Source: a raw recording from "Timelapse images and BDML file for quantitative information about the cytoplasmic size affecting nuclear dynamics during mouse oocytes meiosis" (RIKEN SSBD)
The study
The authors follow live mouse oocytes with normal, experimentally halved or doubled cytoplasm through meiosis I by 3D confocal time-lapse, to test whether cytoplasm size matters for the acentrosomal spindle and chromosome alignment.

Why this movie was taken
It is one of several recordings of oocytes listed as having doubled cytoplasm, made for comparison with other cytoplasm sizes; it was not chosen for what it shows. Magenta: chromosomes (H2B-mCherry). Green: microtubule-organising centres, MTOCs (mNeonGreen-Cep192). Label names are inferred from companion recordings. The spindle is unlabelled and may lie side-on, tilted or end-on. The 53 µm field (0.133 µm per pixel) covers the chromosome region, not the whole cell. Each of the 88 frames is a maximum projection of 28 planes 1 µm apart, so depth is lost; contrast is fixed per channel. The interval is not recorded (3 or 5 min in other recordings of the study, so about 261 or 435 min in all), nor is the time of nuclear envelope breakdown. File names indicate top-hat filtering and registration, so cytoplasm and overall drift are not shown. Sudden dimming may be loss of focus.

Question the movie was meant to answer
In an oocyte with doubled cytoplasm, how do the number, size and positions of the MTOCs and the arrangement of the chromosomes change, if at all, over the recording?

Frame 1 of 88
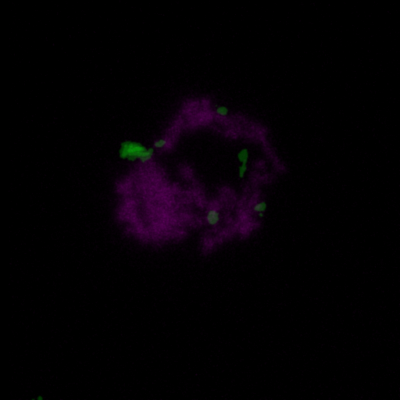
A mouse oocyte has no centrioles, so it builds its first meiotic spindle from many acentriolar MTOCs, which recruit Cep192, a scaffold for microtubule nucleation. In other work, large MTOCs decondense, are stretched along the nuclear envelope by dynein, and break into fragments around envelope breakdown. Microtubules growing around the chromosomes then form a ball, the MTOCs sort toward two poles, and the paired homologues (bivalents) gather at the equator. Doubling the cytoplasm changes the supply of spindle and MTOC material per chromosome set and may dilute nuclear factors; the recording asks whether MTOC sorting and alignment still work.

Here the oocyte is probably still in late prophase, before or close to envelope breakdown. The H2B-marked chromatin is diffuse, not yet resolved into bivalents, and spreads over about 22 µm, roughly a germinal vesicle's width. It partly encircles a chromatin-poor space that is probably the nucleolus. Cep192 is concentrated in one dominant MTOC, 4–5 µm long, at the chromatin margin, with about five smaller ones scattered around or over it in projection. One is drawn out into two joined lobes, perhaps early stretching. A faint speck lies far away, presumably in the cytoplasm. No two-pole arrangement exists yet. The envelope is unlabelled, so its integrity is inferred.

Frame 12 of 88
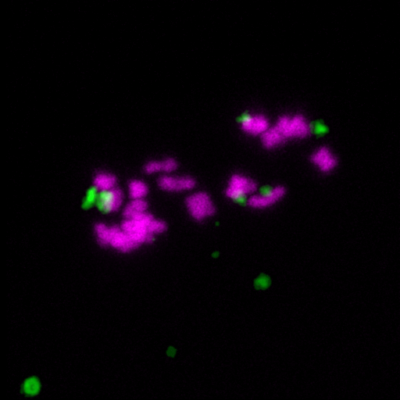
The oocyte has probably broken down its nuclear envelope and entered prometaphase, because its chromatin has condensed into bright, separate bivalents and the presumed nucleolar space closed early in the interval. Condensation came first. The chromosomes then spread mainly in the later part, from about 22 µm to roughly 32 µm across, leaving a crowded group beside the largest MTOC and smaller groups farther off.

The dominant MTOC first stretched along the chromatin margin, then became lobed and is now two adjacent bodies in projection. This fits partial fragmentation, though most of its material stays together. About six MTOCs lie among or beside the chromosomes, so microtubules from several centres may be pulling or pushing bivalents apart before one shared spindle forms; drift after loss of the envelope could contribute.

Several cytoplasmic MTOCs, two of them large, now lie away from the chromosomes. They may have moved into the imaged volume or recruited more Cep192. Neither two poles nor an equator is evident.

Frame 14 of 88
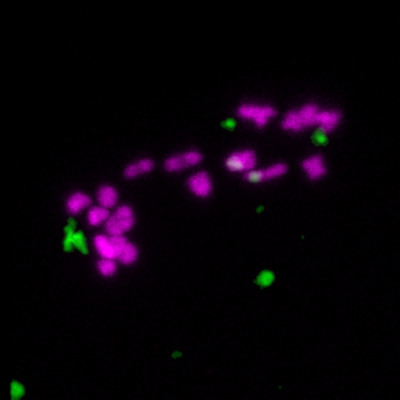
The oocyte is still in early prometaphase, and its chromosomes are dispersing further instead of congressing: over two frames their projected spread grows from about 34 to 38 µm. The dominant MTOC moves about 6 µm, and its group of bivalents shifts the same way while the distant groups move little or the opposite way. The nearby bivalents first curve into an arc facing this MTOC, then separate into distinct bodies on one side of it. This suggests microtubules from the MTOC organise that local group, though rotation or cytoplasmic flow could also contribute.

The dominant MTOC now reads as one branched mass, so the two bodies noted earlier were probably lobes that remain connected, and fragmentation has not advanced. Two slender bivalents form a chain toward the distant groups, perhaps oriented by competing pulls, but they do not clearly lengthen. Smaller MTOCs stay near those groups, one no longer overlapping its chromosome. The large cytoplasmic MTOCs have not joined them, and no common spindle axis is evident.

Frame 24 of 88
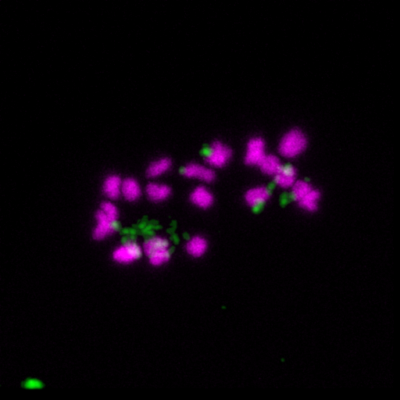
The oocyte is now fragmenting its dominant MTOC and beginning to draw its chromosomes back together, as expected when microtubules from many centres merge into a spindle. The branched mass opens up from about frame 19 and is now a loose cloud of small Cep192 pieces about 9 µm wide. In other oocytes, kinesin-5 (KIF11) drives MTOC fragmentation after envelope breakdown (PMC4501430).

Bivalents that lay to one side of this MTOC now arc around the cloud. The distant group gathers around a second, smaller cluster of fragments about 18 µm away. This suggests two local microtubule assemblies, but because chromosomes surround each cluster rather than lining up between them, these are not clearly poles. Chromosome spread holds near 38 µm until about frame 19, then falls to roughly 31 µm, fastest from about frame 21 on, perhaps as the assemblies link up.

The nearer large cytoplasmic MTOC is bright at frame 20, lost at frame 21, dimly visible again at frame 23 in much the same place, and then lost again. It is therefore probably passing through the edge of the imaged depth rather than joining the chromosomes.

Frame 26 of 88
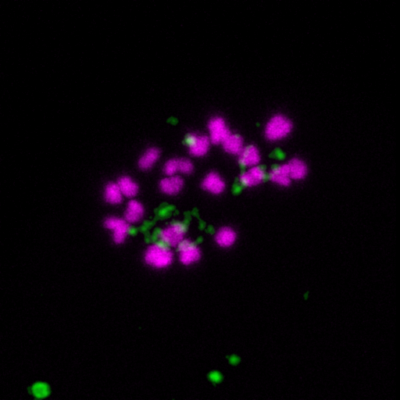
The oocyte is pulling its two local chromosome–MTOC assemblies together, which strengthens the earlier idea that their microtubules are linking up. The fragment cloud and the second Cep192 cluster approach steadily, from roughly 18 to 13 µm apart, and chromosome spread along the long axis falls from about 30 to 27 µm. The whole group grows slightly deeper, becoming more compact rather than flattening into a plate.

The dominant MTOC keeps loosening: its pieces now form an open arch of strands and beads about 11 µm wide, curving around a bivalent. Fragments are probably spreading along microtubules that surround the chromosomes, but they have not sorted to two poles. Two compact chromosome masses beside the cloud resolve into separate bodies, either because bivalents moved apart or because they no longer overlap in projection.

One small MTOC moves outward, clear of the chromosomes, so sorting is not uniformly inward. Two cytoplasmic MTOCs also enter the field's far edge; whether they will join the spindle is unclear.

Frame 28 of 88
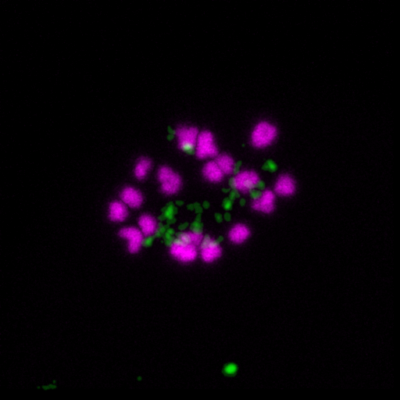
The oocyte is linking its two chromosome–MTOC assemblies into one, probably by merging their microtubules into a common ball. Both Cep192 clusters break further into beads, and the clear gap between them falls from about 6–7 to 2–3 µm, with two beads now bridging it. The cytoplasm-facing edge of the whole chromosome group shrinks only modestly, from about 27 to 25 µm across.

Bivalents now surround most of the fragments in a broad, incomplete ring. The one enclosed by the arch shifts toward the periphery, and another slides past its MTOC, which ends on its inner side. In other mouse oocytes, chromosomes move to the surface of the microtubule ball before congressing; that fits here, though rotation could contribute. No poles or equator have emerged.

The small MTOC that seemed to move outward is beside a bivalent again, so that excursion was not sustained. Of the far cytoplasmic MTOCs, one remains bright, another disappears and the largest shrinks to a faint streak, probably leaving the imaged volume, though fusion of the nearby pair is possible.

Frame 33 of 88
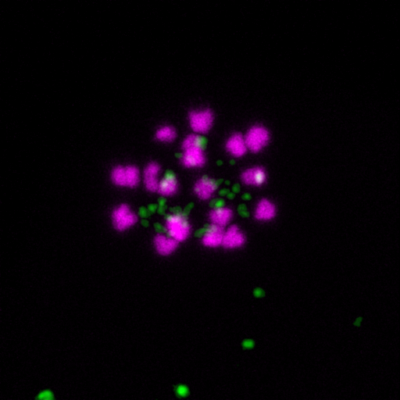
The oocyte is rounding its merged chromosome–MTOC assembly into a ball and redistributing Cep192 fragments around it, still without sorting them to two poles. The group's long axis dips from about 25 to 22 µm by frame 30, then sits near 24 µm, while its depth grows slightly from about 18 to 19 µm, so it becomes rounder rather than forming a plate. Several bivalents now lie over the interior, as expected if they cover a ball's surface in projection.

The arch thins centrally and its fragments separate into two loose, neighbouring groups. One bright fragment shifts to a bivalent and stays with it over several frames; another MTOC moves in from the margin until it overlaps a chromosome. Microtubule transport probably drives these moves, though rotation could contribute.

The large cytoplasmic MTOC promptly reappears at the far edge, so its earlier fading was loss from the imaged depth, not fusion. Other cytoplasmic MTOCs come and go; by the end one lies about 6 µm from the chromosomes, but none has visibly joined.

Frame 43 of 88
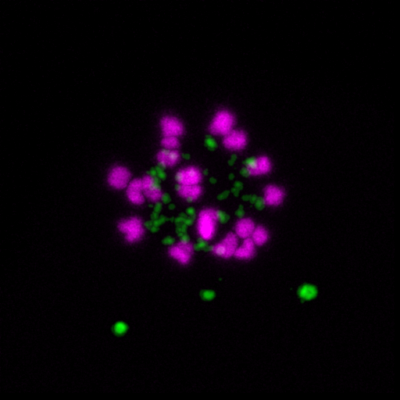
The oocyte has stopped compacting its chromosome–MTOC assembly and is opening it into a hollow arrangement, probably because a growing microtubule ball carries bivalents on its surface. The group keeps a long axis of 23–24 µm while its short axis widens from about 19 to 21 µm, so it becomes nearly round. Most bivalents now form a broad ring, with a few still over the centre. An early chromosome belt seen end-on could look similar.

Cep192 is subdivided further inside the ring, from about 20 to 26 resolvable pieces. The MTOC over one side bivalent loosens into a chain by about frame 38, joining a denser network of beads there; fragments opposite stay sparser. One compact MTOC resists breakup. The two fragment groups persist, but bivalents lie beyond as well as between them, so they are not clearly poles.

Three cytoplasmic MTOCs shift in the same general direction, and the closest ends about 4 µm from the chromosomes. Inward transport could explain this, but because the images are probably registered, so could the assembly moving through the cytoplasm. None has joined; the previously nearest one fades by frame 36 without visible contact.

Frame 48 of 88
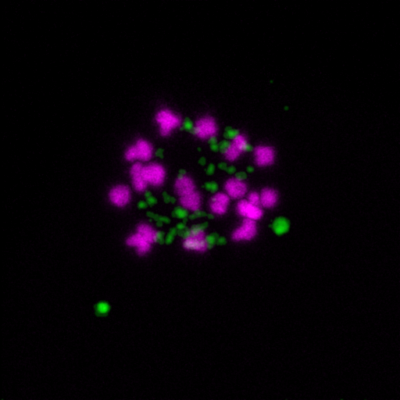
The oocyte appears to be recruiting cytoplasmic MTOCs into its chromosome–MTOC ball. The large one travels about 9–10 µm, more than twice as far as its distant neighbour, and its gap to the nearest bivalents closes from roughly 7–8 to below 2 µm. This unequal movement makes a shift of the registered assembly an insufficient explanation; dynein transport along microtubules reaching from the ball is a likely cause. The smaller MTOC closes in during the first frame, then can no longer be distinguished. It may have merged with Cep192 at the nearest bivalent or left the imaged depth.

The ball itself stays about 23 µm wide, and its bivalents exchange places; the brightest moves from the interior to the side facing the large MTOC. Cep192 fragments form short rods and chains in two fields, now separated by a loose band of bivalents. That could be early sorting, but other bivalents still lie beyond both fields, so neither bipolarity nor an equator is established.

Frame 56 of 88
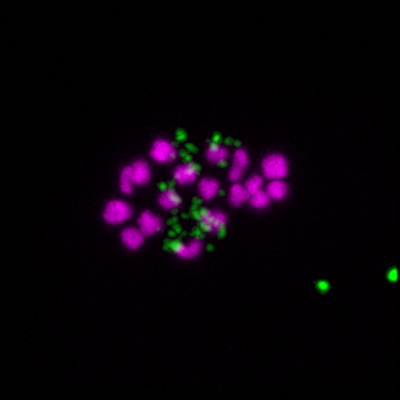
The oocyte appears to be starting to bipolarise its spindle. Cep192 sorts to opposite sides while the bivalents spread across the axis between them. One fragment group moves to the chromosome group's outer margin, with beads protruding beyond the bivalents by frame 52; the opposite group gathers from about 12 to 8 µm wide. The chromosome group then flattens from about 22 × 20 to 24 × 16 µm, shortening along the Cep192 axis first. In other oocytes, kinesin-5 drives this sorting. It remains incomplete: fragments linger between the groups and one bivalent lies beyond the denser group.

The ball also captures the formerly distant cytoplasmic MTOC. It covers about 10 µm, mostly between frames 49 and 52, reaches a bivalent beside the denser group, stays there, and may be loosening by the end. Dynein probably hauled it in.

The large MTOC credited earlier with joining instead vanishes by frame 51 without a matching gain of Cep192 nearby, so its recruitment is unproven; it may have left the imaged depth. Two more cytoplasmic MTOCs enter view.

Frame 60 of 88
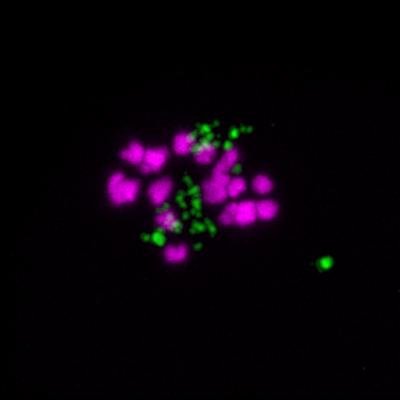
The oocyte advances bipolar sorting, but unevenly. Cep192 fragments that trailed inward from one side gather into a looser cap at the chromosome group's outer margin, leaving a fragment-poor gap by frame 60. The opposite group instead narrows into a column reaching back to the middle, so that pole is not focused. Microtubule sliding and motor-driven clustering probably both contribute.

Chromosomes and MTOCs also turn in the same sense, by roughly 20–25°, as if mechanically joined in one spindle. Meanwhile, bivalents clear the centre: one overlying the denser group moves about 4 µm into a lateral cluster, while another moves outward beneath the cap. One remains beyond the column. The group stays about 23 × 17 µm, so alignment has not tightened into a plate.

The presumed captured MTOC becomes compact and bright again, weakening the earlier suggestion that it was loosening. The remaining nearby cytoplasmic MTOC ends closer to the bivalents, but the assembly's rotation contributes, so this does not establish recruitment.

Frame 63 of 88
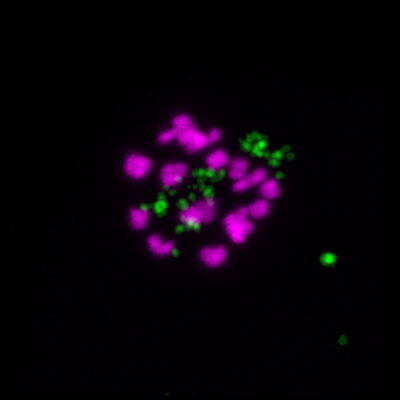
The oocyte separates one Cep192 group as a pole-like cap, but its opposite side does not form a matching pole. By frame 61 the cap pulls clear of the bivalents it overlapped, then stays outside them as two tight clusters. The other fragments open from a column into a loose network surrounded by bivalents.

The chromosome group loses its flattened shape, going from about 23 × 17 to 19 × 18 µm. Either the young spindle is tilting, with its second pole above or below the ring, or bipolar sorting is unstable. Cap, bivalents and inner MTOCs turn together by roughly 25–30°, supporting mechanical coupling.

Bivalents also shift within the assembly: one moves about 4 µm onto the inner fragments, and another passes the captured MTOC to lie outside it. Alignment has therefore not progressed.

The bright cytoplasmic MTOC stays nearly still and keeps a gap of about 7–9 µm to the bivalents, so its earlier approach was probably due to the assembly's rotation, not recruitment.

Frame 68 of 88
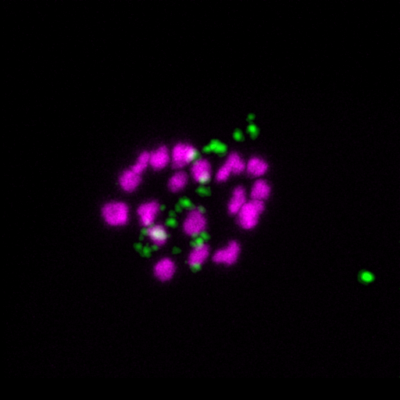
The oocyte fails to consolidate its pole-like Cep192 cap. The cap starts reshaping by frame 64 and becomes a chain: one compact body slips back against the bivalents, while three beads trail outward. The cap's clean separation in the last note was therefore temporary, which favours unstable pole focusing, though tilt could still contribute.

On the other side, the inner network splits by frame 67. Some beads emerge at the outer margin, roughly opposite the cap, while others remain between bivalents. This could be renewed sorting toward a second pole, but fragments still span the interior.

Cap and bivalents turn together by roughly 25–30°, but now in the opposite sense to the previous interval. The assembly is thus mechanically coupled yet rocks back and forth, as if its axis has not settled. A clumped bivalent group unfolds into an arc by frame 65, but the roughly 22 × 18 µm ring shows no clear plate.

The bright cytoplasmic MTOC's gap to the bivalents widens by about 6 µm, so recruitment remains unsupported. Its fainter neighbour disappears by frame 68 without contact.

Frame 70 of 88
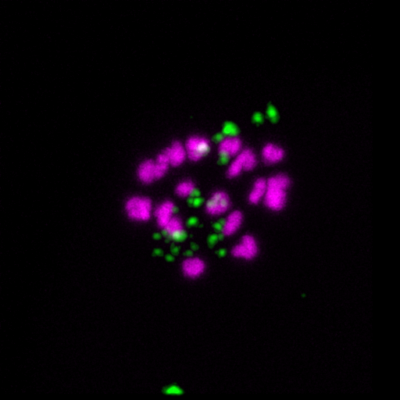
The oocyte resumes a partial separation of its Cep192 groups, but still has no focused second pole. The cap's compact body and the beads opposite it move about 2 µm farther apart, as expected if sliding microtubules lengthen a young spindle. Outer bivalents show little common rotation, so these are mainly movements within the assembly.

Between the fragments opposite the cap, a chromosome-poor space opens: one bivalent travels about 4 µm inward from the margin, mostly by frame 69, and a central one shifts about 2 µm toward the cap. Spindle microtubules or chromosome-bound motors probably move them. Yet one bivalent remains beyond this region, and several Cep192 beads arc around the central bivalent, then overlie it. The ring stays about 22 × 19 µm, without a plate.

The captured MTOC slips to its bivalent's edge, still close by. The bright cytoplasmic MTOC probably leaves the registered field rather than joining; another enters at the opposite margin.

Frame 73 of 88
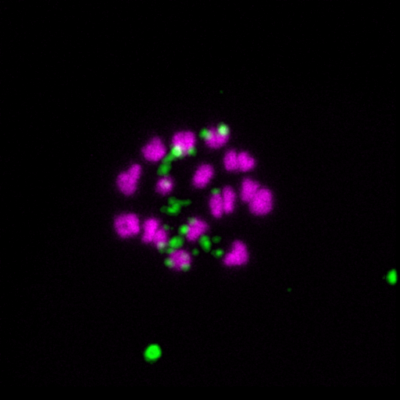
The oocyte is losing its partial pole separation: the Cep192 cap collapses back into the chromosome ring. Its compact body slips between bivalents in the first frame and then lies on their inner side, while the trailing outer beads draw in onto a neighbouring bivalent. By frame 72 fragments form a broken chain across the interior; some upper beads then read as a rod. The captured MTOC probably slides into this chain. Inward microtubule-motor forces may be outweighing outward sliding, although a tilting spindle would also foreshorten the separation.

Opposite, the chromosome-poor space reported earlier closes as the outlying bivalent moves roughly 3 µm inward and the central one shifts back, so that opening was transient. The ring stays near 21 × 18 µm, with no plate.

The newly entered cytoplasmic MTOC comes closer, but a faint Cep192 speck shifts similarly, so assembly movement or cytoplasmic flow could explain this without recruitment.

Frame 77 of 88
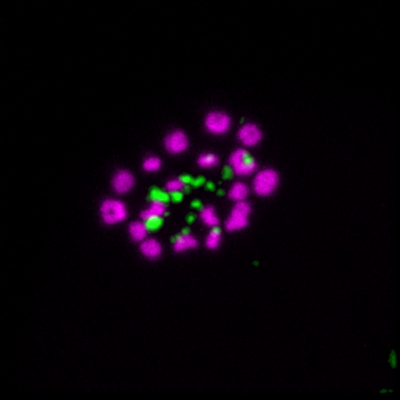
The oocyte probably recruits the large cytoplasmic MTOC this time: it crosses about 11 µm in one frame and reaches the chromosome margin by frame 74, then slips between bivalents on that side and remains compact through frame 77. The chromosome ring barely moves during the jump, so dynein hauling along microtubules, known to move cytoplasmic MTOCs in other mouse oocytes (PMC4501430), is now likelier than the drift or flow suggested before.

The spindle then seems to turn toward end-on, mainly between frames 75 and 76. Several outer bivalents change from elongated or two-lobed to round, one with a dim centre, as expected if bivalents stretched between poles are viewed along that axis. The outlying Cep192 beads, which briefly protruded again, draw in, and both fragment groups converge inside the ring, becoming a loose arc by frame 77. Tilting therefore explains the earlier cap collapse better than it seemed, although true loss of pole separation remains possible. The chromosome group becomes more oval, from about 21 × 19 to 24 × 17 µm. Inner bivalents stay elongated, so a complete equatorial belt is not established.

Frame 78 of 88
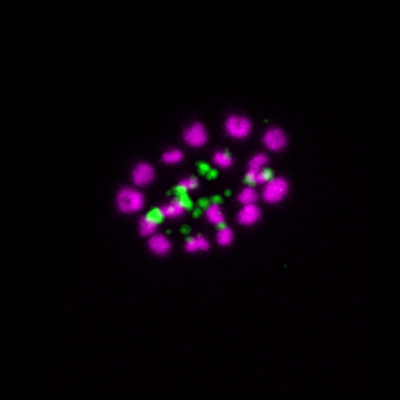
The oocyte keeps its spindle probably close to end-on and reshuffles Cep192 fragments inside the chromosome ring. Most outer bivalents stay round, and another now has a dim centre, which strengthens the end-on reading. In such a view two poles would overlap, so the lack of two Cep192 groups does not argue against bipolarity. Nor do bivalents inside the ring have to be misaligned: in other mouse oocytes, chromosomes occupy both the rim and the inner region of the spindle equator (PMC12457643). On one flank, a two-lobed body becomes rounder and its neighbour looks C-shaped. Each could be two bivalents overlapping in projection, so turning of single bivalents is not shown.

The loose MTOC arc breaks up within this one frame: part gathers into a tight cluster away from the inner bivalents, the brightest pieces form a short rod between two of them, and other beads remain scattered. Local motor-driven clustering could do this, although pieces at different depths may merely overlap.

The large compact MTOC slips roughly 2 µm relative to the inner bivalents, onto an outer one, without fragmenting. The ring turns by only about 5–10° and stays near 24 × 17 µm. Its common shift is shared by nearby cytoplasmic specks, so it does not show spindle migration.

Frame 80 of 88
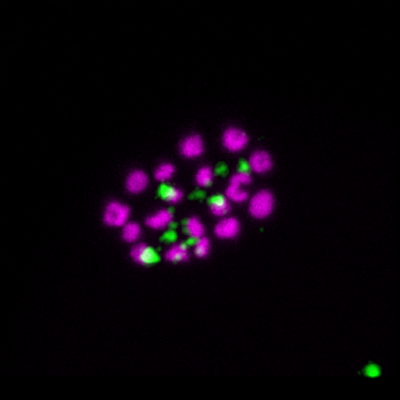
The oocyte redistributes its Cep192 among bivalents across the chromosome ring without yet reducing the number of pieces: about a dozen are resolvable throughout. The rod between the inner bivalents breaks up. The brightest clump shifts onto one inner bivalent, then by frame 80 lies beside its neighbour; others rest on or near bivalents on the opposite flank. Transport along local microtubules, perhaps including kinetochore fibres, could do this, though overlap in depth limits what can be paired from frame to frame.

The large compact MTOC also moves, roughly 3–4 µm relative to the ring, passing from one outer bivalent to the next without fragmenting. That fits transport within the spindle rather than a fixed attachment.

Most outer bivalents stay round, so an end-on view remains likely, and the inner ones may simply lie in the middle of the equator. The chromosome group narrows slightly along its short axis, to about 24 × 15 µm, as it would if the equator were compacting or the spindle tilting a little. On one flank a C-shaped body, perhaps two overlapping bivalents, keeps its outline while Cep192 moves away from its sides.

A distant cytoplasmic MTOC enters by frame 79 but shows no approach.

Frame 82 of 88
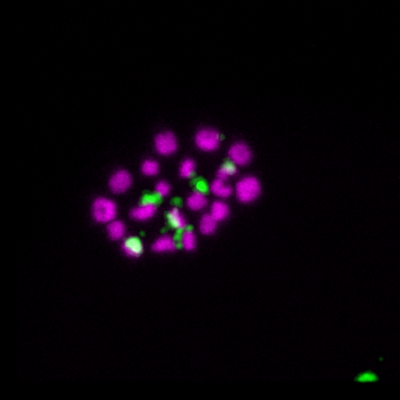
The oocyte merges its Cep192 into fewer clumps: the pieces resolvable inside the chromosome ring fall from about 14 to 8, while their total signal falls much less. In other mouse oocytes, MTOCs merge as the spindle poles assemble (PMC4501430); here two poles would overlap in the probable end-on view. Clumps also still move between bivalents. On one side, a compact clump slides about 2 µm from a small inner bivalent to its elongated neighbour by frame 81, then spreads between both. The bright clump across the ring shifts off its inner bivalent and returns partway a frame later, if it is the same clump. Fragments nearer the large MTOC gather at one inner bivalent, and several then form a short bead chain beside it.

The chromosomes now resolve into about 20 bodies, matching the mouse's 20 bivalents, so homologues have probably not separated. In this count the C-shaped body is two overlapping bivalents, and an outer body resolves into two in the same way.

The bivalents are settling: they shift only about 0.4–0.5 µm per frame relative to one another, against 0.6–0.9 µm in many earlier frames. The ring stays near 23 × 16 µm with most outer bivalents round. The large compact MTOC stays with its outer bivalent, and the distant cytoplasmic one does not approach.

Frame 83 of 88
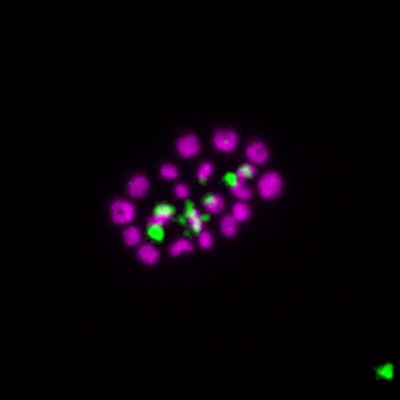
The oocyte is drawing Cep192 inward from the chromosome ring, into several separate foci. The large compact MTOC leaves its outer bivalent and moves roughly 3 µm relative to it. It now sits against an inner elongated bivalent that carries another clump on its opposite side. This bivalent and its clump shift slightly toward the arriving MTOC, perhaps because their microtubules have engaged. Motor transport within the spindle is likely, since the bivalents themselves barely rearrange, shifting only about 0.3 µm relative to one another.

Fragments elsewhere also redistribute. The bead chain leaves its outer bivalent, and Cep192 now lines a more central one as a rod flanked by beads. Across the ring, the bright clump moves nearly 2 µm to the neighbouring bent pair of bivalents, apparently leaving a dimmer piece on the inner bivalent.

The chromosome group stays near 23 × 15 µm with its inner bivalents in place. Such stillness fits bivalents held at a metaphase equator seen nearly face-on, although displacement along the viewing axis cannot be judged. The distant cytoplasmic MTOC shares the assembly's roughly 2.5 µm shift, so it is not approaching.

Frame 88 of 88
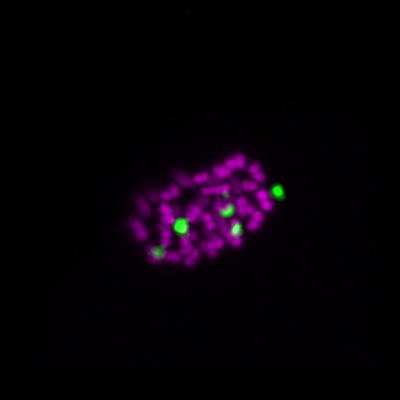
The oocyte probably enters anaphase I: its homologues separate almost synchronously, presumably as separase cleaves cohesin along the chromosome arms. Bivalents stay mostly round and nearly still through frame 86, become notched or four-lobed throughout the group at frame 87, and are replaced at frame 88 by many smaller, two-lobed bodies, clearly more than 20. Tilting alone would not multiply them. The group first narrows along its short axis, from about 15 to 13 µm by frame 86, perhaps as the plate tightens before anaphase or tilts slightly. As the homologues part, its long axis also shortens, from about 23 to 19 µm, as expected if two chromosome sets move along the viewing axis and overlap in projection. Lagging chromosomes cannot be excluded.

The inner bivalents therefore probably belonged to a plate seen face-on, with two poles superimposed.

Cep192 has already consolidated before separation: it stays as about 6–9 resolvable pieces from frame 83 through 87, with the large MTOCs meeting and parting again. At frame 88 five or six compact foci remain, one just outside the chromosomes, but the Cep192 signal near the chromosomes drops by about 40% while the H2B signal hardly changes. Material leaving the imaged depth, perhaps as poles move apart along the viewing axis, is therefore at least as likely as sudden clustering. The distant cytoplasmic MTOC disappears by frame 87 without visible contact.

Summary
Without centrioles, the mouse oocyte builds its spindle from Cep192-containing MTOCs. Unlabelled microtubules and motors probably fragment and sort them while moving the bivalents. Times assume 3 or 5 min per frame. Mouse oocytes usually become bipolar about 4 h after envelope breakdown and take 8–12 h over meiosis I (PMC5797964), so 5 min is likelier.

At frame 1, diffuse chromatin lies beside one dominant MTOC. Bivalents condense by frame 12 (33 or 55 min), suggesting envelope breakdown, and disperse to about 38 µm. The dominant MTOC fragments from about frame 19, and by frame 28 (81 or 135 min) chromosomes and fragments are merging into one assembly. Partial bipolar sorting appears by frames 56–60 (165–177 or 275–295 min), then becomes unclear while the assembly turns about 25–30° one way (frames 60–63) and back (63–68). By frame 77 (228 or 380 min), round outer bivalents suggest a spindle seen nearly end-on. Over frames 80–86 the bivalents almost stop rearranging and the chromosome group narrows, as in a metaphase plate seen face-on. At frames 87–88 (258–261 or 430–435 min), bivalents give way to many smaller bodies, probably as homologues separate in anaphase I.

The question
The movie answers partly. Near the chromosomes, about six MTOCs, one dominant (frame 1), become about 20 resolvable pieces (frame 28), then 25–28 (frames 40–47). These fall to about 11–20 (frames 60–76) and, mainly over frames 80–83, to 6–9, before probable anaphase. Five or six compact foci remain at frame 88, but part of the signal is lost there. MTOC positions change from the chromatin margin to the assembly's interior, partly to opposite sides (frames 56–60), then back inside the chromosome ring. Chromosomes disperse, compact and form a ring about 23 µm across, whose short axis shrinks from about 19 µm (frame 73) to 13 µm (frame 86). Two other doubled oocytes and an electrofusion control show two opposed Cep192 clusters in side view; this oocyte never does so clearly, but its viewing angle may hide them. Projection prevents true counts and cannot establish pole focusing, complete alignment or lagging chromosomes. One oocyte cannot show that doubling caused any of this.

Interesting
1. One large cytoplasmic MTOC moves about 11 µm in one frame (frames 73–74; roughly 2–4 µm/min), then stays compact inside the ring. This could be dynein capture of an MTOC that has missed the fragmentation period. Confidence is moderate for entry, low for mechanism. Photoconverting cytoplasmic MTOCs, labelling microtubules and acutely inhibiting dynein would test it.

2. Cep192 pieces merge into a few clumps over frames 80–83, just as the bivalents settle and several frames before homologues separate. Anaphase signals are therefore not needed to start it; clustering as poles mature, known in other mouse oocytes (PMC4501430), fits better. The fall in number is clear in projection, its mechanism is not. At frame 88, Cep192 signal drops about 40% without a matching loss of H2B, so that change may be loss from depth. Deeper z-stacks with labelled microtubules, and inhibiting pole-focusing motors in metaphase, would test this.

3. Bivalents spread from 22 to about 38 µm, with one group following the dominant MTOC (frames 12–14), before regathering. Two other doubled oocytes spread to about 37 and 45 µm, and the sparsely sampled control to about 30 µm, so dispersal is not peculiar to this oocyte and may be larger with more cytoplasm. Several local microtubule arrays may act before one spindle dominates; the cause is uncertain. Microtubule imaging, nocodazole and laser ablation of that MTOC, compared across cytoplasm sizes, would test this.

